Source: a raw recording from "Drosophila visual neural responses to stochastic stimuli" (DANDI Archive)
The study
The authors alter ion channel expression in single cell types of the fly motion-detection circuit and ask how the timing of excitatory and inhibitory inputs relates to the speed tuning of the direction-selective T4 and T5 cells. Tm3 is an excitatory medulla input to T4.

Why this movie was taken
It is one of many recordings collected to measure response dynamics in control and manipulated flies; nobody chose this excerpt for an event. A living female Drosophila with RNAi against the potassium channel slowpoke in Tm3 was imaged by two-photon (930 nm) in the optic lobe. The single grey panel shows ArcLight fluorescence in Tm3 neurons; ArcLight dims slightly on depolarisation, so signals may be too small to see. The session used visual stimuli, but what was shown during this clip is not stored; stripes or uniform flicker are probably stray stimulus light. The clip covers raw frames 6616-7395 of 10060, 4 averaged per frame (195 frames, 0-59.69 s at a stated 13 Hz; the series header says 3 Hz, taken as an error). Frames appear already motion-corrected, so black margins and jumps can occur; 1 px smoothing, fixed contrast, no bleaching correction. Scale not recorded; orientation may be rotated or mirrored.

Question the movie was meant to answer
How does the voltage signal of Tm3 neurons with slowpoke knockdown vary over time during a visual-stimulus session?

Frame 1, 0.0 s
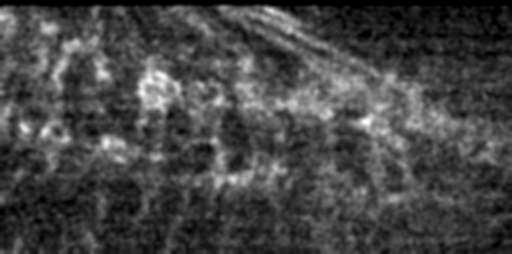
Tm3 neurons carry brightness-increase signals through the fly's medulla. From other work, photoreceptors drive lamina L1 cells, and Tm3 collects L1 output on arbors in the outer medulla layers. It then sends an axon inward through layers 9-10, where it excites T4 with acetylcholine, and on to the lobula. Tm3 is thought to signal largely with graded voltage, so its channels help set when excitation reaches T4 relative to other inputs. Slowpoke is a calcium-activated potassium channel that normally helps repolarise the membrane; its knockdown would probably slow or enlarge responses, although compensation by other channels could mask this. The experiment asks how Tm3 voltage varies over time under that manipulation.

ArcLight sits in the membrane, which fits the hollow rings and paired outlines here: neurites and swollen arbors lit at their edges around dark interiors. Tm3 processes form patchy, roughly layered arbors joined by thin columnar neurites, while a bundle of parallel fibres runs obliquely along the tissue edge, possibly axons or cell-body fibres. I cannot assign specific layers. The differing brightness among arbors probably reflects membrane amount and expression more than voltage, so one frame cannot tell whether Tm3 is resting or depolarised; this is only the starting reference.

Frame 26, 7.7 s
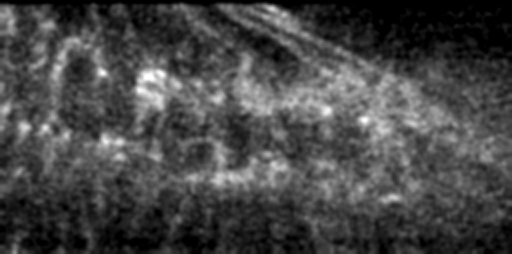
Tm3 shows no clear voltage event over these 7.7 s, but what the fly was probably shown changes partway through. Until about 3.4 s fine, regular bands of stray light cross the tissue; from about 3.7 s they give way to broad patches of light that jump irregularly from frame to frame, also beyond the fibre bundle where there is little labelled membrane. This is probably the visual stimulus switching from a steady or regular display to irregular flicker, so it gives a rough clock for what Tm3 should be responding to.

With stray light discounted, the labelled membrane averages about 2-3% brighter during the flicker than before it. ArcLight would do that if Tm3 hyperpolarised slightly, but the difference is near the noise limit, so I would not claim it. The arbors, columnar neurites and fibre bundle persist, and no group of terminals dims and stays dim. The ring-like arbor and small neurites change outline from moment to moment mostly because few photons arrive per frame; the brain also jitters slightly. Four-frame averaging, about 0.3 s, would blunt brief Tm3 responses.

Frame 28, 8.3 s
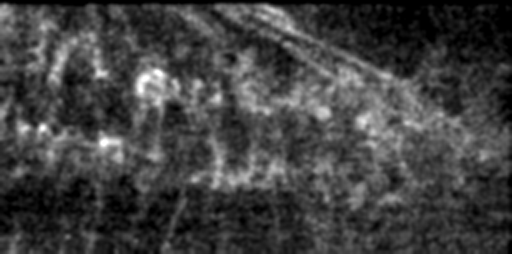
Tm3 again gives no readable voltage response in this 0.6 s. ArcLight dims on depolarisation, so a fall in signal is what Tm3 excitation would produce, but the membrane signal at 8.0 and 8.3 s, with stray light discounted, sits close to its average for the flicker period. The darkening is mainly in the sparsely labelled tissue, while the ring-like arbor and the brightest terminals stay bright, so it belongs to the irregular stray flicker that began at about 3.7 s. One frame of that flicker catches light and dark moments at different depths of the scan, so it cannot tell us whether the fly has just seen a brightening or a dimming, nor which way Tm3, an ON cell, should move.

Thin columnar neurites show more clearly between the arbor layers and below them, and some small terminals change outline. Lower background and photon noise account for this, rather than growth in half a second.

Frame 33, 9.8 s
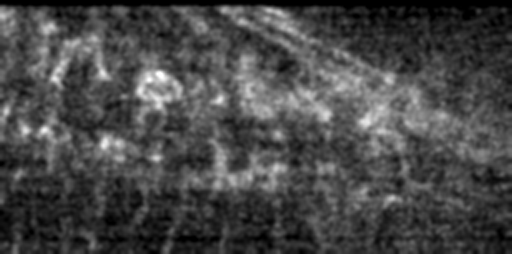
Tm3 dims as a population for the first time in the clip, most likely because many cells depolarise together. At about 8.5 s the irregular stray flicker stops and fine, regular bands return, and within one frame the labelled membrane loses signal everywhere: at 8.6 s the pooled ArcLight signal is about 12% below its level during the flicker, at 8.9-9.2 s still 6-8% below, and by 9.5-9.8 s it is partly back. The largest arbor and the arch-shaped neurites fall most, near 12% and 8-11%, the fibre-entry zone about 9%, the lower arbors 6-10% and the oblique fibres about 4%. Stray light was measured beside the membrane and discounted, and its level hardly changes.

This fits a response to the end of the flicker: a fast drop followed by repolarisation over about a second. If the display became steadily brighter, an ON cell would be excited, but the stray light does not show such a rise. A movement out of focus should blur membranes as well as dim them, and I see no general blurring. One event cannot exclude movement.

Single terminals seem to split or spread in these frames, and a small ring comes and goes, but photon noise on fixed shapes looks the same. Whether slowpoke loss stretched this recovery cannot be told without a control.

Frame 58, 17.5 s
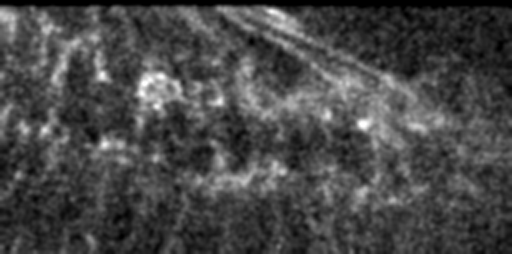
Tm3 returns to its usual membrane signal and stays there. The dimming that began at about 8.6 s is over by 10.2 s, so the presumed depolarisation lasted roughly 1.5 s, and the pooled ArcLight signal then varies only within noise up to 17.5 s. At about 13.5 s the fine stray-light bands give way again to irregular flicker, 10 s after the first such change, so the stimulus probably repeats in cycles of about 10 s. Tm3 shows no comparable dimming at this switch; a brightening of 1-2%, in the direction of hyperpolarisation, is too small to trust.

The anatomy does not change. The oblique strands, a compact terminal beside them and the fine neurites below the lower arbor layer look sharper or fainter from frame to frame, but averaged over a few seconds they keep the same form, so photon noise and slight jitter explain this better than a drift of focus. The ring-like arbor likewise keeps one form when averaged, a rim with a main pocket, a side lobe and two processes beneath it. It could be one lobed swelling or several packed Tm3 branches.

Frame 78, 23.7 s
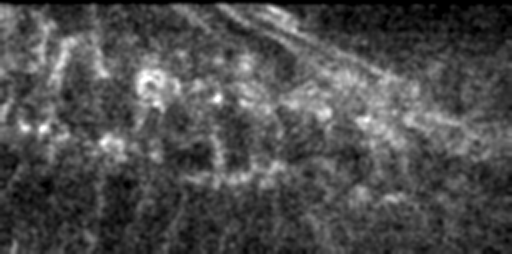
Tm3 probably depolarises again when the flicker ends. At about 18.4 s the irregular stray light is replaced by fine bands, and the pooled ArcLight signal averages about 4% below its flicker level over the next 1.2 s, with clear lows at 18.8 and 19.4 s, and is back by 19.7 s. The drop is smaller than the one at 8.6 s and taken alone is near the noise limit, but it comes at the same point of the stimulus cycle, 10 s later. It is largest in the arch-shaped neurites, the largest arbor and the fibre-entry zone, about 5-8%, and weak in the lower arbors. The dark bands at 18.5-22.8 s are that stray light, not Tm3 voltage.

A vertical neurite runs from the upper terminals toward the lower arbor layer, most clearly at 19.7, 21.5 and 23.7 s. It is probably a Tm3 axon linking two arbor levels of one column, the route by which a graded depolarisation would spread toward the outputs. The fine neurites below the lower arbor layer and the pair beneath the ring-like arbor also remain; their coming and going from frame to frame is mostly photon noise.

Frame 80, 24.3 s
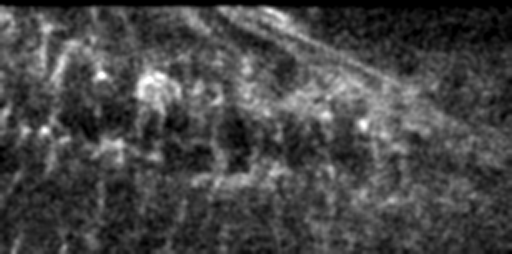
Tm3 gives no separable voltage response in this 0.6 s, just after the stray light has turned irregular again at about 23.6 s. The pooled ArcLight signal stays at its usual level, which agrees with the earlier starts of flicker: Tm3 does not dim when the flicker begins.

The whole field slips slightly between 24.0 and 24.3 s, arbors, fibres and terminals together, by less than a tenth of the ring-like arbor's width. This is the living brain moving in the plane, not one column responding. The apparent opening of the ring-like arbor into an arch, the compact terminal's turn into a dimmer hook and the brightening of a small terminal near the arch-shaped neurites are within what photon noise does to fixed shapes during such a slip. ArcLight's few-percent changes would not redraw a terminal either.

Below the hook the vertical neurite is almost continuous to the lower arbor layer, which fits its linking two levels of one Tm3 cell. The spaces between columns darken because stray light happens to be low at that depth in this frame.

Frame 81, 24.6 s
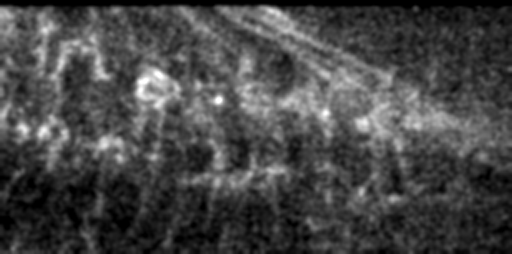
Tm3 shows no voltage response in this 0.3 s. Its pooled ArcLight signal is unchanged, and the field slides part of the way back from its slip at 24.3 s, so small structures are sampled slightly differently. The hook near the ring-like arbor looks like a compact, bright terminal again; hyperpolarisation would brighten ArcLight, but by a few percent and without gathering a curved outline into a point.

The arch-shaped neurites form a nearly continuous loop whose descending limb ends in the small bright spot seen at 24.3 s, so that spot is probably part of this limb. In the lower arbor layer a small ring beside the steady terminal is visible, with a process descending from it, probably a lasting Tm3 branch or swelling that single frames show only when photon noise allows.

The tissue below darkens while the spaces between columns above brighten. During this irregular flicker stray light falls on different depths in each frame, so this is not layer-specific voltage. Slowpoke's effect cannot be read here.

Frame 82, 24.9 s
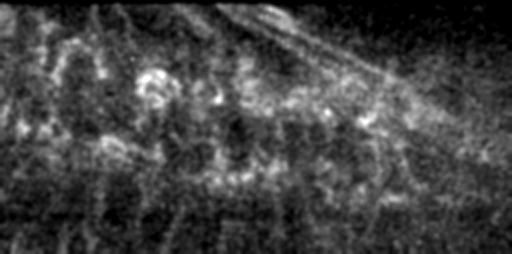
Tm3 again gives no voltage response I can separate from noise in this 0.3 s. The sparsely labelled region beyond the oblique fibres goes nearly black next to the upper part of the bundle, while a haze strengthens farther along its edge. Tissue with little ArcLight membrane cannot report Tm3 depolarisation this strongly, and the irregular stray flicker is still running, so stray light is the cause.

The fibres can be followed into the arbor zone, suggesting they are Tm3 processes entering the neuropil there; whether they are axons or cell-body fibres remains open. Below that zone, two thin neurites descend toward the lower arbor layer, probably further columnar links like the vertical one. If so, depolarisation in the upper arbors has several parallel routes to the deeper outputs.

The compact terminal looks like a hook again and the ring-like arbor shows several dark pockets, but a fixed outline with this much photon noise would look the same. Slowpoke's effect stays untested.

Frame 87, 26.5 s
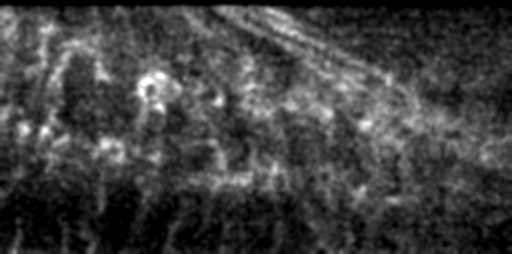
Tm3 shows no voltage response I can separate from noise over these 1.6 s of irregular stray flicker; its pooled ArcLight signal stays at the flicker level throughout. A possible link in its arbors can be seen. A thin sideways process meets the top of the short vertical neurite above the lower arbor layer, clearest at 25.2 and 26.5 s. It may be a lateral Tm3 branch, though two crossing neurites could look the same. In connectomic work, Tm3 gathers L1 input from several neighbouring columns (PMC4496578), though that pooling is done by its wide upper dendrites, and this process lies deeper.

The ring-like arbor looks filled at 26.2 s and open around one round pocket at 26.5 s, and the compact terminal weakens and recovers twice. Repeated depolarisation could dim the terminal, but other Tm3 membranes do not dim with it, and these fluctuations do not carry over from one frame to the next beyond what photon noise and slight in-plane jitter of the brain produce. The darkening beneath the lower arbors, strongest at 26.5 s, is stray light, leaving slowpoke's effect untested.

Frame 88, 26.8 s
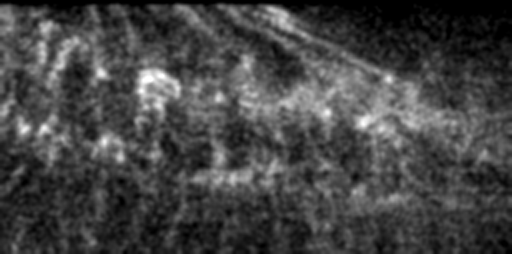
Tm3 shows no voltage response I can separate from noise in this 0.3 s. Its pooled ArcLight signal is unchanged, and the field slips slightly within the plane, all structures together. The ring-like arbor looks like a broad arch with two short processes beneath, and the small ring in the lower arbor layer like separate spots, while its two neighbours stay bright. Depolarisation would dim these membranes without rearranging them; the rearrangement is what photon noise and the slip do to fixed shapes, and the two processes beneath the arbor are lasting parts of it.

Several thin neurites enter above the arch-shaped processes, roughly parallel to the oblique fibres, and the bundle itself consists of separate strands with an unlabelled gap beneath it. Tm3 processes therefore probably enter this neuropil at several points, as expected of a cell type repeated across columns, although whether these are axons or cell-body fibres remains open.

The tissue below the lower arbors brightens as the area beyond the bundle darkens, which is the irregular stray flicker. Slowpoke's effect remains untested.

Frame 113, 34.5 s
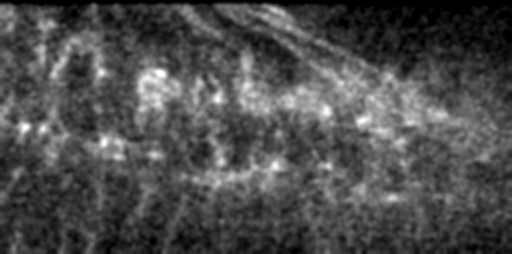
Tm3 dims again at the end of a flicker period, for the third time. The irregular stray light stops at about 28.4 s and fine bands follow; over the next 1.2 s the pooled ArcLight signal averages about 4% below its flicker level, lowest at 28.6 and 29.2 s, and it is back by 29.5 s. The drop is strongest in the largest arbor, 9-10%, moderate in the arch-shaped neurites and weak in the fibre bundle and fibre-entry zone. A single event this small could be noise, but three at 10 s intervals, each at the same switch, are more likely a stimulus-locked depolarisation of many Tm3 cells. At about 33.5 s the flicker returns and Tm3 does not dim.

The two processes beneath the ring-like arbor look like open legs at 28.0 s, a closed loop at 32.0 s and open again by 33.2 s; with this few photons, fixed legs would look equally variable. ArcLight marks membrane, so they could be two branches or opposite walls of one thick Tm3 process.

At 34.5 s the lower fibre strand runs into the arbor zone beneath the unlabelled gap, and a process descends from this zone, clearest at 30.8 s, possibly an axon bending toward deeper layers. Slowpoke's part in the response cannot be judged without a control.

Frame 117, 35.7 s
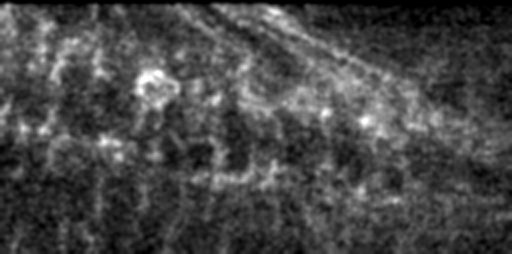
Tm3 gives no voltage response I can separate from noise over these 1.2 s of irregular stray flicker, and its pooled ArcLight signal stays at the level usual for flicker. The ring-like arbor looks like a cluster with several pockets at 34.5 s, an arch on two legs at 34.8 s and a nearly continuous rim by 35.4-35.7 s. Depolarisation would dim the rim, not close it. Photon noise on one fixed outline gives the same variety, so these frames do not decide between one large Tm3 swelling on a stalk and several packed branches.

The thin sideways process again meets the top of the short vertical neurite by 35.7 s. Its return in the same place, about nine seconds after it was last noted, makes a lasting anatomical contact likely, either a lateral branch or a fixed crossing.

The deeper tissue darkens by 35.1 s and recovers by 35.7 s, while its thin neurites remain traceable at 35.1 s. Stray light on that part of the scan explains this, not Tm3 voltage. Slowpoke's effect stays untested.

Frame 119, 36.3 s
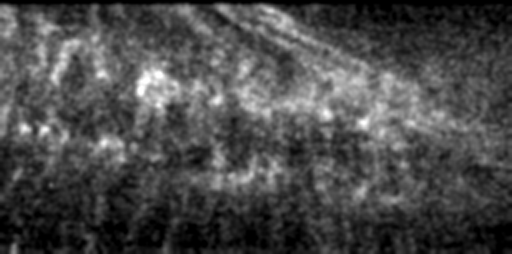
Tm3 shows no voltage response I can separate from noise in this 0.6 s; the irregular stray flicker continues and the pooled ArcLight signal stays near its usual level. The largest arbor looks like a nearly continuous rim at 35.7 s and like a bright patch with small pockets by 36.3 s. Hyperpolarisation would brighten ArcLight membrane slightly, but it would not put membrane into an unlabelled interior. Averaged over several frames the arbor keeps its pockets, so the filling is mostly photon noise, and both readings of it, one lobed swelling or packed branches, stay open.

The arch-shaped neurites become clearer as the sideways process near the short vertical neurite fades; both are faint enough for noise to hide or reveal them. By 36.3 s a faint strand continues obliquely past the fibre entry, possibly a Tm3 process running farther along the neuropil edge.

The deeper tissue darkens progressively while the two steady lower terminals stay lit, which is stray light rather than depolarisation. Slowpoke's effect remains untested.

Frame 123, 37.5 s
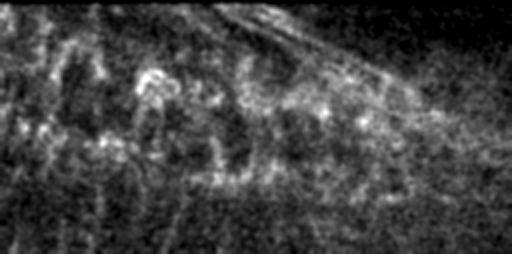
Tm3 shows no voltage response I can separate from noise over these 1.2 s of continuing flicker. Two terminals below the fibre entry stay lit throughout. One stretches into a bar at 36.9 s and looks rounder and weaker by 37.5 s, while its neighbour also changes outline, but each terminal's brightness scatters by about 12-16% between successive frames without any trend. A few-percent response in one column would be lost in that scatter, so single terminals are not a usable readout here, whereas pooling all the labelled membrane can resolve changes of several percent, and it shows none. The persistence of the terminals argues only against a large, sustained voltage change.

The largest arbor looks like a pocketed patch until 37.2 s and like a rim with a main lobe, a smaller side lobe and two legs by 37.5 s. This last view matches its averaged form, so it has at least two lasting membrane compartments, whether branches or a lobed swelling.

Thin neurites are traceable below the lower arbors by 37.5 s, probably axons heading deeper. The deep tissue brightens and darkens with the stray light; slowpoke's effect remains untested.

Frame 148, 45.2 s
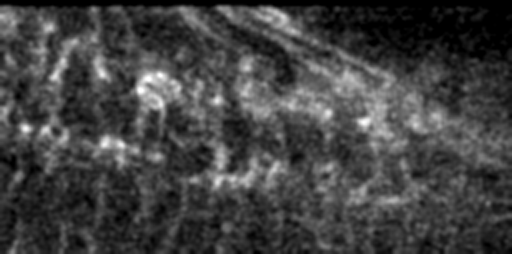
Tm3 shows at most a weak response as another flicker period ends. At about 38.5 s the irregular stray light gives way to fine bands, the switch that was followed by dimming of the Tm3 population three times before. This time the pooled ArcLight signal falls only about 2% and cannot be told from noise, although the largest arbor and the fibres drop about 4%. The response, if it is one, therefore varies in size between repeats. Flicker returns at about 43.6 s, again without dimming.

Two terminals below the fibre entry look weak at 42.8 s, and the one nearer the tissue edge is bright again by 44.0 s. The stimulus does not switch then, the pooled signal is unchanged, and such lows are common for these terminals, so photon noise explains them better than shared excitation. Likewise the rounder ring at 40.0-41.2 s, the arch at 44.0 s and the inner loop at 45.2 s in the largest arbor are within what noise does to one fixed outline.

Two neurites descending from the fibre entry at 40.0 s probably belong to columnar links, and the small ring in the lower arbor layer is visible again by 45.2 s, supporting a lasting structure. Slowpoke's effect remains untested.

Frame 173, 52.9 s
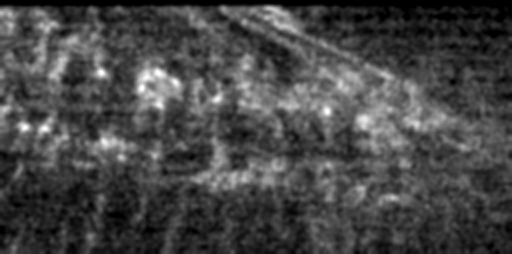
Tm3 dims clearly as a population once more. The irregular stray light ends at about 48.4 s and fine bands return; at 48.6-48.9 s the pooled ArcLight signal is about 9% below its level during the flicker, it is still about 5% below at 49.2-49.5 s, and it is back near its usual level by about 50 s. The largest arbor, the middle upper arbors and the lower arbors fall 7-11%, the oblique fibres about 6% and the fibre-entry zone and arch-shaped neurites 2-3%. This is the same point of the roughly 10 s cycle as at 8.6, 18.8 and 28.6 s, so a depolarisation shared by many Tm3 cells at the end of the flicker is the likeliest cause. It recovers within 1-1.5 s.

The general softening at 49.2 s, in the two terminals below the fibre entry, the two steady lower terminals and the largest arbor, falls within this dimming; the changes of outline that go with it are photon noise.

Near the tissue edge a thin neurite can be followed from the fibre-entry zone toward a flat process in the lower arbor layer, clearest at 49.2-51.7 s, probably another columnar link carrying Tm3 signals between levels. Whether slowpoke loss shapes the response needs control flies.

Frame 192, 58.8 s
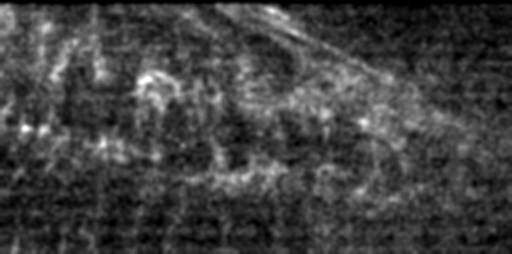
Tm3 ends this interval with a sharp drop across the population. Fine stray-light bands give way to irregular flicker at about 53.5 s, without a dimming of Tm3, and the flicker stops at about 58.4 s. At 58.8 s the pooled ArcLight signal is about 9% below its flicker level: 5% down among the arch-shaped neurites and lower terminals, 8% in the middle arbors and 10% toward the fibre entry, with no shift of the tissue. This is the same point of the stimulus cycle as the earlier drops, so shared depolarisation of Tm3 is again the likeliest reading.

Of the two terminals below the fibre entry, the one nearer the tissue edge stays bright while its neighbour, still bright at 57.8 s, is weak by 58.8 s. That is not a selective response of one column: all regions dim, and single-terminal differences of this size are ordinary photon noise.

Two neurites descend side by side from the fibre-entry zone at 54.8-56.0 s and are visible again at 58.8 s, supporting lasting columnar links, probably Tm3 axons. At 56.0 s the deep tissue darkens strongly while its thin neurites remain traceable, which is stray flicker rather than depolarisation.

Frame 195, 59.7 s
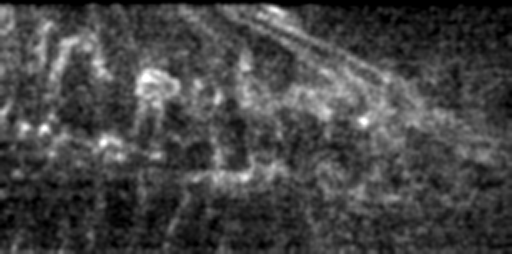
Tm3 stays dimmed and then begins to recover as the clip ends. The pooled ArcLight signal is still about 8-9% below its flicker level at 59.1-59.4 s and about 5% below at 59.7 s, so this presumed depolarisation lasts at least a second. Fine stray-light bands continue, as after every earlier drop. The terminal that looked weak at 58.8 s is brighter again at 59.7 s.

The largest arbor appears as a rim with a main lobe, a side lobe and two legs, which is also its averaged form, so these are lasting compartments, either branches or a lobed swelling. A diffuse band continues past the fibre-entry zone along the neuropil edge, probably Tm3 processes running to other columns, and a slanted neurite descends from the lower arbors, probably an axon heading deeper.

Across the minute, Tm3's anatomy keeps its form. Its membrane dims by a mean of about 5% each time the flicker gives way to bands, clearly at 8.6, 48.6 and 58.8 s, less so at 18.8 and 28.6 s and hardly at 38.7 s. That pattern fits a stimulus-locked depolarisation. Confirming it and testing slowpoke's effect need stimulus records and matched control flies.

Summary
Tm3 neurons relay brightness-increase signals from the lamina through the medulla. From other work, they pool L1 input over several columns (PMC4496578) and probably excite T4 with acetylcholine (PMC5435463). They are thought to signal largely with graded voltage. Slowpoke normally helps repolarise membranes, so its loss could prolong or enlarge Tm3 responses.

Stray light shows that the stimulus probably alternated every 5 s or so: fine, regular bands, then irregular flicker starting at about 3.5, 13.5, 23.5, 33.5, 43.5 and 53.5 s. When the flicker gave way to bands, the ArcLight signal of the Tm3 membranes fell within a frame and usually recovered within 1-1.5 s. Averaged over 1.2 s, the drops were 9, 4, 4, 2, 7 and 7% at about 8.6, 18.8, 28.6, 38.7, 48.6 and 58.8 s; the last had only begun to recover when the clip ended. Starts of flicker brought no dimming.

Over the minute, the arbors and columnar neurites kept their form. The changing outlines of the largest arbor and of single terminals are mostly photon noise with slight jitter of the brain.

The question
Tm3 voltage probably varies with the stimulus: many cells seem to depolarise briefly and together each time the flicker ends. The support is timing and form. The pooled dimming is larger than at random times, it scales with membrane brightness without reshaping the membranes, as a shift or defocus would, and neither stray light nor its bands change enough to explain it. It is a population result; single terminals are too noisy to follow. The third to last drop is within noise, and a movement or other artefact locked to the stimulus is not fully excluded. Between these moments there is no sustained shift beyond a few percent, and faster responses are hidden by the roughly 0.3 s averaging.

Slowpoke's contribution cannot be judged. A control fly with readable stray-light alternation showed no such drop within about 1%; another, with poorly defined switches, showed about 2%. A second knockdown fly instead dimmed gradually through the flicker, reaching its minimum near the switch. Depth, expression and perhaps stimulus differ among these flies.

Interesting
First, Tm3 responds at the end of the flicker rather than at its start. An ON cell would depolarise if mean brightness rose there, but the stray light shows no rise; release from adaptation or inhibition is another guess. I am fairly confident of the dimming, less of its cause. Stimulus records and a voltage-insensitive membrane marker would decide.

Second, the drops differ in size between repeats and between arbors, averaging about 8% in the largest arbor and 3-5% in the other arbors and fibres. This could be different stimulus sequences, local voltage or background light. Repeats of one known stimulus in control and knockdown flies would also show whether recovery is slowed, which is what slowpoke loss predicts.

Third, one arbor is larger than its neighbours and keeps a lobed rim on two legs. It could be packed branches, a normal swelling, or one enlarged by ArcLight expression or the knockdown. I am confident it persists, not of its cause; sparse labelling and blinded comparison with controls would test this. A sideways process meeting the short vertical neurite (25.2, 26.5, 35.7 s) is likewise lasting, but may be a branch or a crossing.

